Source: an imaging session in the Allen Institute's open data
# The visual cortex cells that fire when the picture goes away

In the upper layers of this mouse's primary visual cortex, a strong moving pattern did little to raise the total activity of the excitatory cells. It changed which cells were active. A few sharply tuned cells switched on, and a group that had been busy in front of the blank screen fell nearly silent.

That second group, about one cell in eight, is the most striking thing in the recording. When a fast pattern vanished, the group burst into activity within a fifth of a second. When a slow pattern vanished, it stayed subdued. The same group responded when the resting mouse twitched, but hardly at all if a strong pattern was on the screen. In these cells, vision seems to control whether a signal about the animal's own state leads to firing.

## The circuit and the experiment

Layer 2/3 of primary visual cortex receives visual signals from layer 4 and the thalamus, combines them with feedback and arousal signals, and sends the result to other cortical areas. Its excitatory pyramidal cells fire sparsely under strong local inhibition. Two kinds of inhibitory cell may matter for what follows. Somatostatin cells inhibit pyramidal cells, and VIP cells inhibit somatostatin cells, thereby releasing the pyramidal cells. Neither kind was the target of this recording, so their roles below are inferred from other work.

The mouse was a four-month-old female with the calcium indicator GCaMP6f in upper-layer excitatory neurons of the Cux2 lineage. A two-photon microscope followed 1,005 cell bodies for about an hour, 9.5 times a second. They lay in eight planes, from 77 to 250 µm deep, under one patch of cortex 400 µm wide. "Activity" here means a cell's large calcium transients, with the glow of the surrounding tissue removed. It mostly reflects bursts of spikes.

There was no task. The mouse stood head-fixed on a wheel and watched gratings, striped patterns that drifted in one of eight directions for two seconds, with one second of grey between them. In two blocks, contrast varied from 5 to 80% at a drift rate of 1 Hz. In two others, drift rate varied from 1 to 15 Hz (25 to 375 degrees per second) at 80% contrast. Stripe width was fixed, so faster gratings also flickered faster. Of the 1,120 trials, 25 were blank, and six minutes of grey divided the session. The mouse ran for only 4% of the time, and the visual results describe trials without running.

The standard result held. Some 37% of cells were tuned for direction or orientation, and about 4% gave a large transient to any one strong, slow grating. That was enough to identify the direction on 98% of held-out trials at 80% contrast, and on 66% even at 5% contrast, against a chance level of 12.5%.

## Gratings suppress the cells that are busiest on grey

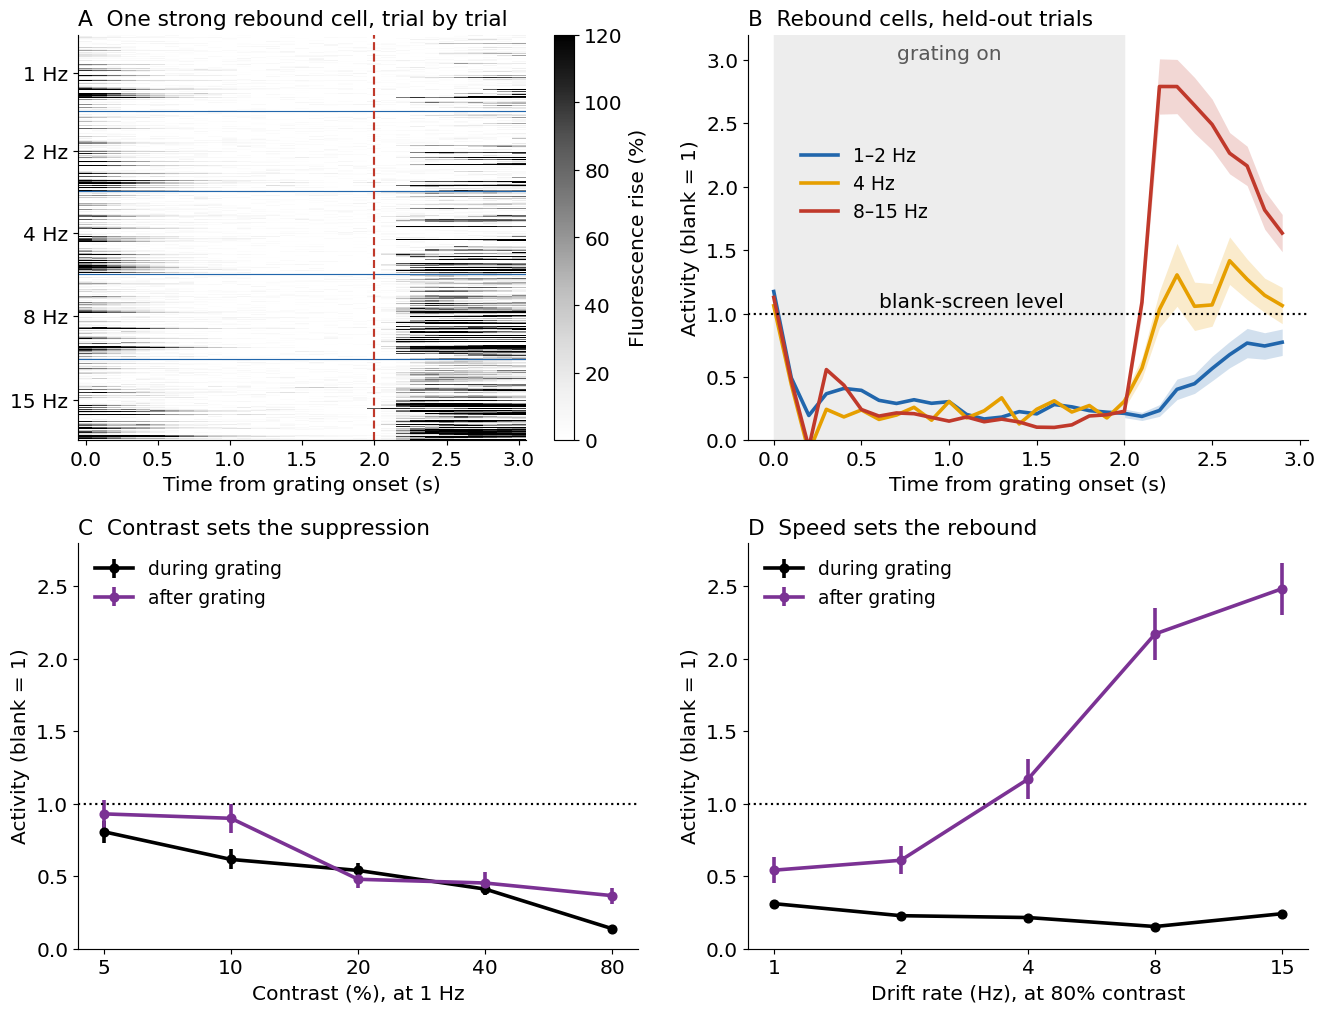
In 119 cells, 12% of the population, activity rose significantly when a fast grating ended. I call them rebound cells. Panel A shows one of the strongest, with the end of the grating marked by the dashed line. The dark streaks at the left are left over from the preceding grey interval.

These cells dominated the resting circuit. During the six minutes of grey they supplied half of all activity. The typical one gave 1.9 large transients a minute, against 0.5 for other cells. Gratings shut them down more strongly as contrast rose (panel C). On trials not used to pick the cells, their activity was 81% of the blank-screen level at 5% contrast, 54% at 20% contrast, and about 21% across all gratings of 80% contrast. The shutdown took about 0.2 seconds and lasted as long as the grating.

Rebound cells were scattered across the field and were equally common in the upper and lower planes. They do not form a sharply separate class, because 39% of them were also tuned for direction, about the same share as in the whole population.

Their suppression probably comes from inhibition recruited by the large pattern. Other work has shown that somatostatin cells respond to high-contrast gratings, while VIP cells respond to faint ones and are suppressed by strong ones (Millman and colleagues, 2020, eLife). A pyramidal cell that gets little excitation from the grating would feel mainly this shift towards inhibition.

## Speed decides what happens when the grating ends

Slow and fast gratings both suppressed the rebound cells deeply, to 27% and 20% of the blank level. What followed was very different (panels B and D above). In the second after a 1–2 Hz grating, the cells recovered to only 0.6 times the blank level. After an 8–15 Hz grating they overshot to 2.3 times that level (95% interval 1.9 to 3.0), peaking 0.2 to 0.3 seconds after the screen went grey. The crossover lay near 4 Hz. These figures weight quiet and busy cells equally; in the group's summed activity the overshoot was about 1.6-fold.

The burst said little about the direction that had been shown. Its overall size was the same for all eight directions, and only 4 of the 119 cells had a rebound that depended on direction. It appeared in both speed blocks. The equally weighted average was still about twice the blank level on trials when the wheel did not move, so a startled jump does not explain it.

The burst was unevenly shared. The most reliable cell joined in after 79% of fast gratings, the median rebound cell after only 8%. About half of the rebound cells were individually more active after fast gratings than after slow ones, and the rest may simply have been recovering from suppression. Summed over all cells, activity was 1.6 times higher just after a fast grating than during it, but that excess rested on about 20 strong cells. Even without them, the population was about 1.7 times more active after fast gratings than after slow ones.

Slow gratings left a depression that outlasted them. Activity across the whole population fell to about 60% of the blank level in the following gap. Tuned cells also responded about 17% less when the previous grating had 80% contrast than when it had 5–10%.

In anaesthetised mice, pyramidal cells in this area can rebound when artificially driven inhibition is switched off (Shapiro and colleagues, 2025, Journal of Physiology). Release from inhibition alone does not explain why similar suppression had such different sequels, although calcium cannot show how far below threshold a silent cell sits. My guess is that slow gratings leave lingering inhibition or adaptation, whereas the inhibition from fast gratings ends abruptly. Alternatively, these cells may prefer a still scene. Neurons that respond when a grating stops moving tend to prefer low speeds (Muzzu and Saleem, 2021, Cell Reports), but the gratings here vanished and never stood still.

## A twitch excites the same cells, unless a strong grating is on

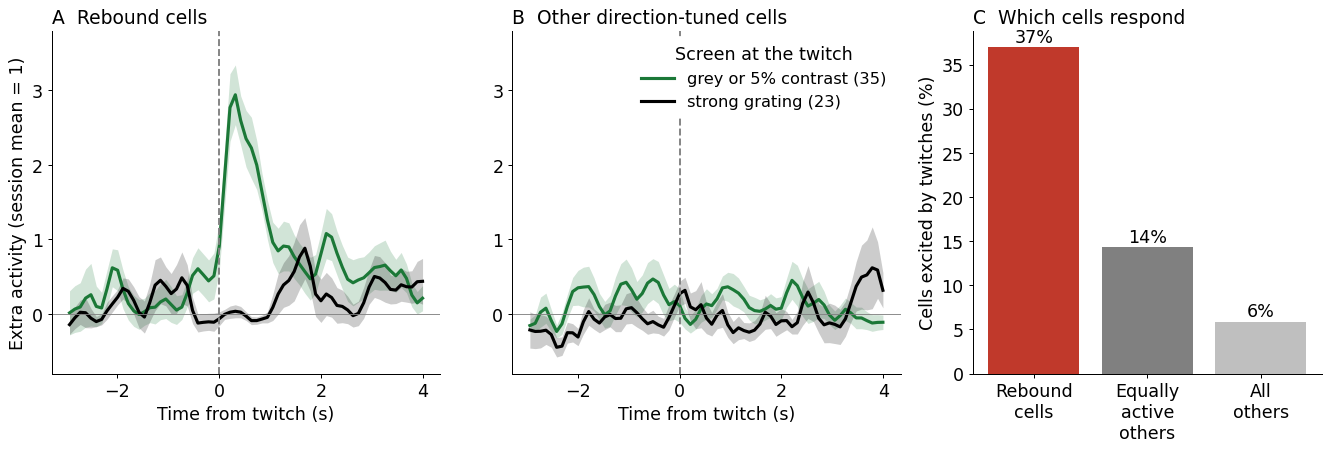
The resting mouse made 101 isolated twitches, typically rocking the wheel by 2.5 mm for 0.6 seconds. Twitches excited 37% of rebound cells, compared with 6% of all other cells and 14% of equally active ones (panel C). The overlap is telling, because rebound cells were defined by their visual responses alone.

The response depended on the screen. Panel A shows the activity that a twitch added to what the same screen produced in a calm mouse. When the screen was grey or nearly so, a twitch raised the average rebound cell's activity to 3.1 times the calm level (35 twitches, 95% interval 2.6 to 3.7). The response peaked about 0.3 seconds after the movement began. During a grating of 40–80% contrast, the figure was 0.9 (23 twitches, interval 0.6 to 1.3), although the twitches were of similar size. The group's summed activity, which favours the busiest cells, still rose about 1.4-fold from its suppressed level. The late bump in the black trace comes as those gratings end. The other direction-tuned cells showed no such burst on either screen (panel B).

Movement of the brain under the microscope is an unlikely cause, since it would not depend on what the screen showed. Nor were twitches simply coinciding with rebounds. The 12 twitches in the long grey period also raised activity, by 2.8 times.

The cells followed the movement and did not anticipate it. In the second or so before the first slight shift of the wheel, neither the rebound cells nor the population as a whole became measurably more active.

A plausible mechanism is that each twitch comes with a pulse of arousal that recruits VIP cells and briefly releases the pyramidal cells. A strong grating, by driving somatostatin cells and suppressing VIP cells, would close that route. More simply, the signal may still arrive but find the inhibited cells too far below threshold to fire. Both are hypotheses. No pupil or eye measurements were available, so arousal, body sensation and an accompanying eye movement cannot be told apart.

## Running lifts both tuned cells and rebound cells

The mouse ran for about 140 seconds, nearly all of it in four bouts. Total activity rose about 1.5- to 2-fold in each. Tuned cells responded about 1.6 times more strongly to their preferred gratings, the familiar increase in visual gain during locomotion.

Running significantly excited 114 cells and suppressed 13. Fifteen cells were excited by both running and twitches, close to the 11 expected by chance, so running neither singled out the twitch-excited cells nor avoided them. Running also did what a twitch barely could, raising the activity of rebound cells about 2.4-fold during strong gratings. The visual block on these cells is therefore not absolute.

Sustained locomotion probably brings a stronger and broader drive than a twitch, including changes in the input from the thalamus. The evidence for single cells is thin, however. It rests on 44 grating trials, and a cell's modulation agreed only weakly from one bout to the next, with correlations of 0.35 or less.

## Contrast changes which cells fire

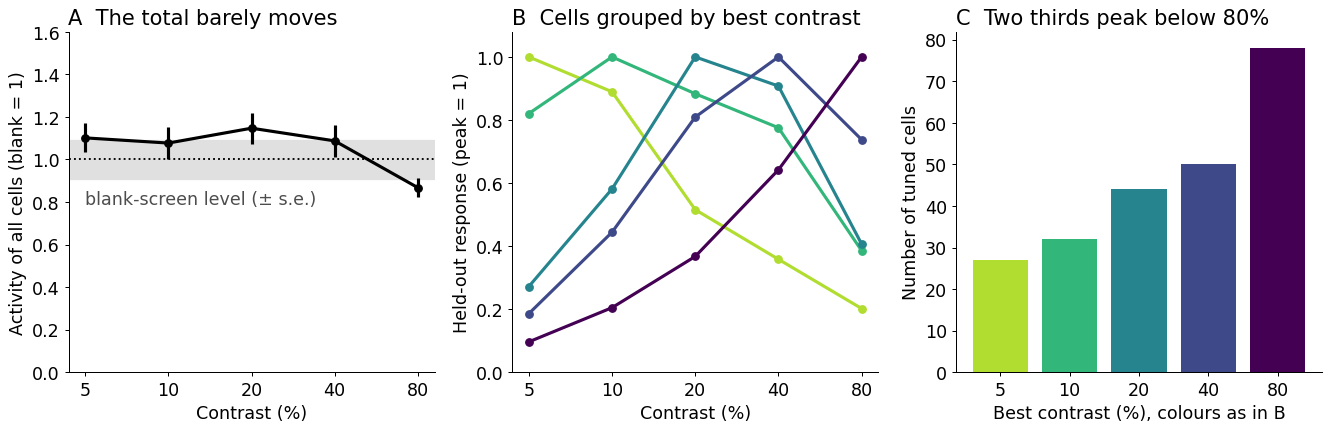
A sixteenfold increase in contrast did not increase the population's summed activity. It stayed near 1.1 times the blank level from 5 to 40% contrast, and was 0.9 times that level at 80% (panel A). The blank level is itself uncertain by about a tenth. The final dip did not hold throughout the session, since the identical grating gave 1.2 in the speed blocks.

Beneath this flat total, cells took turns. Of 231 cells tuned in the contrast blocks, two thirds responded best below 80% contrast, and 45% responded best at 20% or less (panel C). On held-out trials, the cells preferring 20% or less gave just over a third of their best response at 80% (panel B). With only about 14 repeats of each stimulus, the fall at high contrast was individually significant in 50 cells, or 22%. Contrast preferences held between the two halves of the session, with a correlation of 0.64.

Cells kept their orientation as contrast changed. Of 85 cells tuned at both low and high contrast, 83 preferred nearly the same axis. Yet the population's direction-specific pattern at 10% contrast correlated only 0.34 with that at 80%, compared with 0.83 for the same grating shown in different blocks. The identity of the active cells revealed which of the five contrasts was present on 59% of trials. Total activity revealed it on 21%, which is chance.

Millman and colleagues found many cells preferring low contrast in layer 2/3 of the same mouse line, and this session confirms it in a resting animal. The likely cause is that inhibition grows with contrast and overtakes excitation at a different point in each cell. Some rebound cells may be the extreme of that range, with a best contrast close to zero, although the tuned ones showed no special liking for faint gratings.

## Cells that prefer fast motion lie deeper

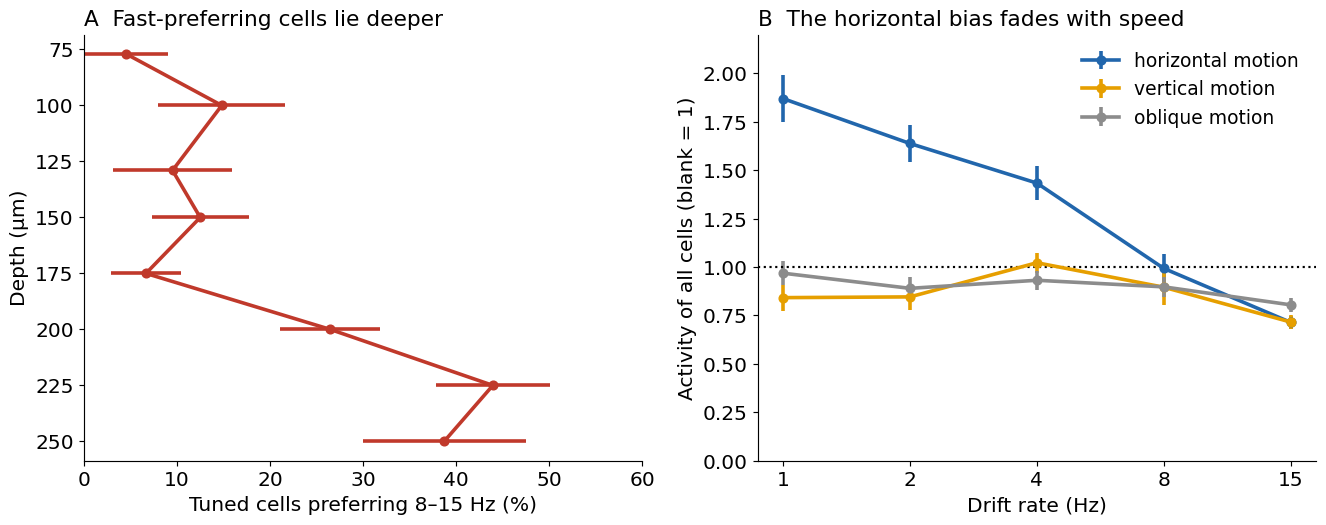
Preferred speed changed within the layer (panel A). From 77 to 175 µm deep, only 10% of tuned cells (15 of 155) preferred 8 or 15 Hz. From 200 to 250 µm, 36% did (59 of 165). The difference appeared in both halves of the session. It was larger among the most reliable cells, 6% against 46%, so noisier signals at depth are an unlikely explanation. Preferred contrast did not change with depth.

Lower layer 2/3 cells are known to receive more input from layer 4, while upper cells receive a larger share from within their own layer (Weiler and colleagues, 2022, Cerebral Cortex). Each extra synaptic stage tends to filter out rapid fluctuations, which could leave the uppermost cells with mainly slow signals. The change looks like a step between 175 and 200 µm, but eight planes in one mouse cannot distinguish a border from a gradient.

## Slow horizontal motion has an advantage

At 1 Hz and 80% contrast, vertical stripes moving horizontally evoked 2.1 times as much total activity as horizontal stripes moving vertically, or about 1.5 times when weaker calcium signals are counted too. At 8–15 Hz the ratio was 1.06 (panel B above). Horizontal motion was the only kind that lifted the population clearly above its blank-screen level, and the fastest gratings pushed it down to about 0.7 of that level. The flat total described earlier is thus an average over directions at one slow speed, and the balance between excitation and suppression is not exact.

Different cells carried the two regimes. Among cells preferring 1–2 Hz, 62 favoured horizontal motion and 27 vertical. Among those preferring 4 Hz or more, the counts were 35 and 55. The bias at slow speeds held in both halves of the session and in both upper and lower planes. The preference for front-to-back over back-to-front motion that Millman and colleagues reported for faint gratings was only weakly present. It appeared at 10% contrast but not at 5%.

The horizontal bias could be inherited from direction-selective pathways that begin in the retina and are tuned to slow motion. It could also be peculiar to this patch of the visual field, or reflect the eyes following slow stripes. The recording cannot decide among these.

## What this session adds up to

In this mouse, the grey screen was an active condition for layer 2/3, with its own set of cells. Gratings replaced that set with tuned cells, selected by direction, contrast and speed, at little net cost in activity. The displaced cells returned in a burst after fast motion, and they responded to small body movements when visual drive was weak.

These are observations from one animal, one hour and one patch of cortex. The focus appears to have drifted during the session, which changed the brightness of some cells but cannot account for differences between interleaved trials. The boundary of the rebound group depends on how strictly it is drawn, and a few members may be dendrites of their neighbours. Counting such cases once leaves 102 cells with the same behaviour. The link to VIP and somatostatin cells remains a guess, with a testable prediction: VIP cells should burst after fast gratings but not slow ones, and strong gratings should block their response to a twitch.

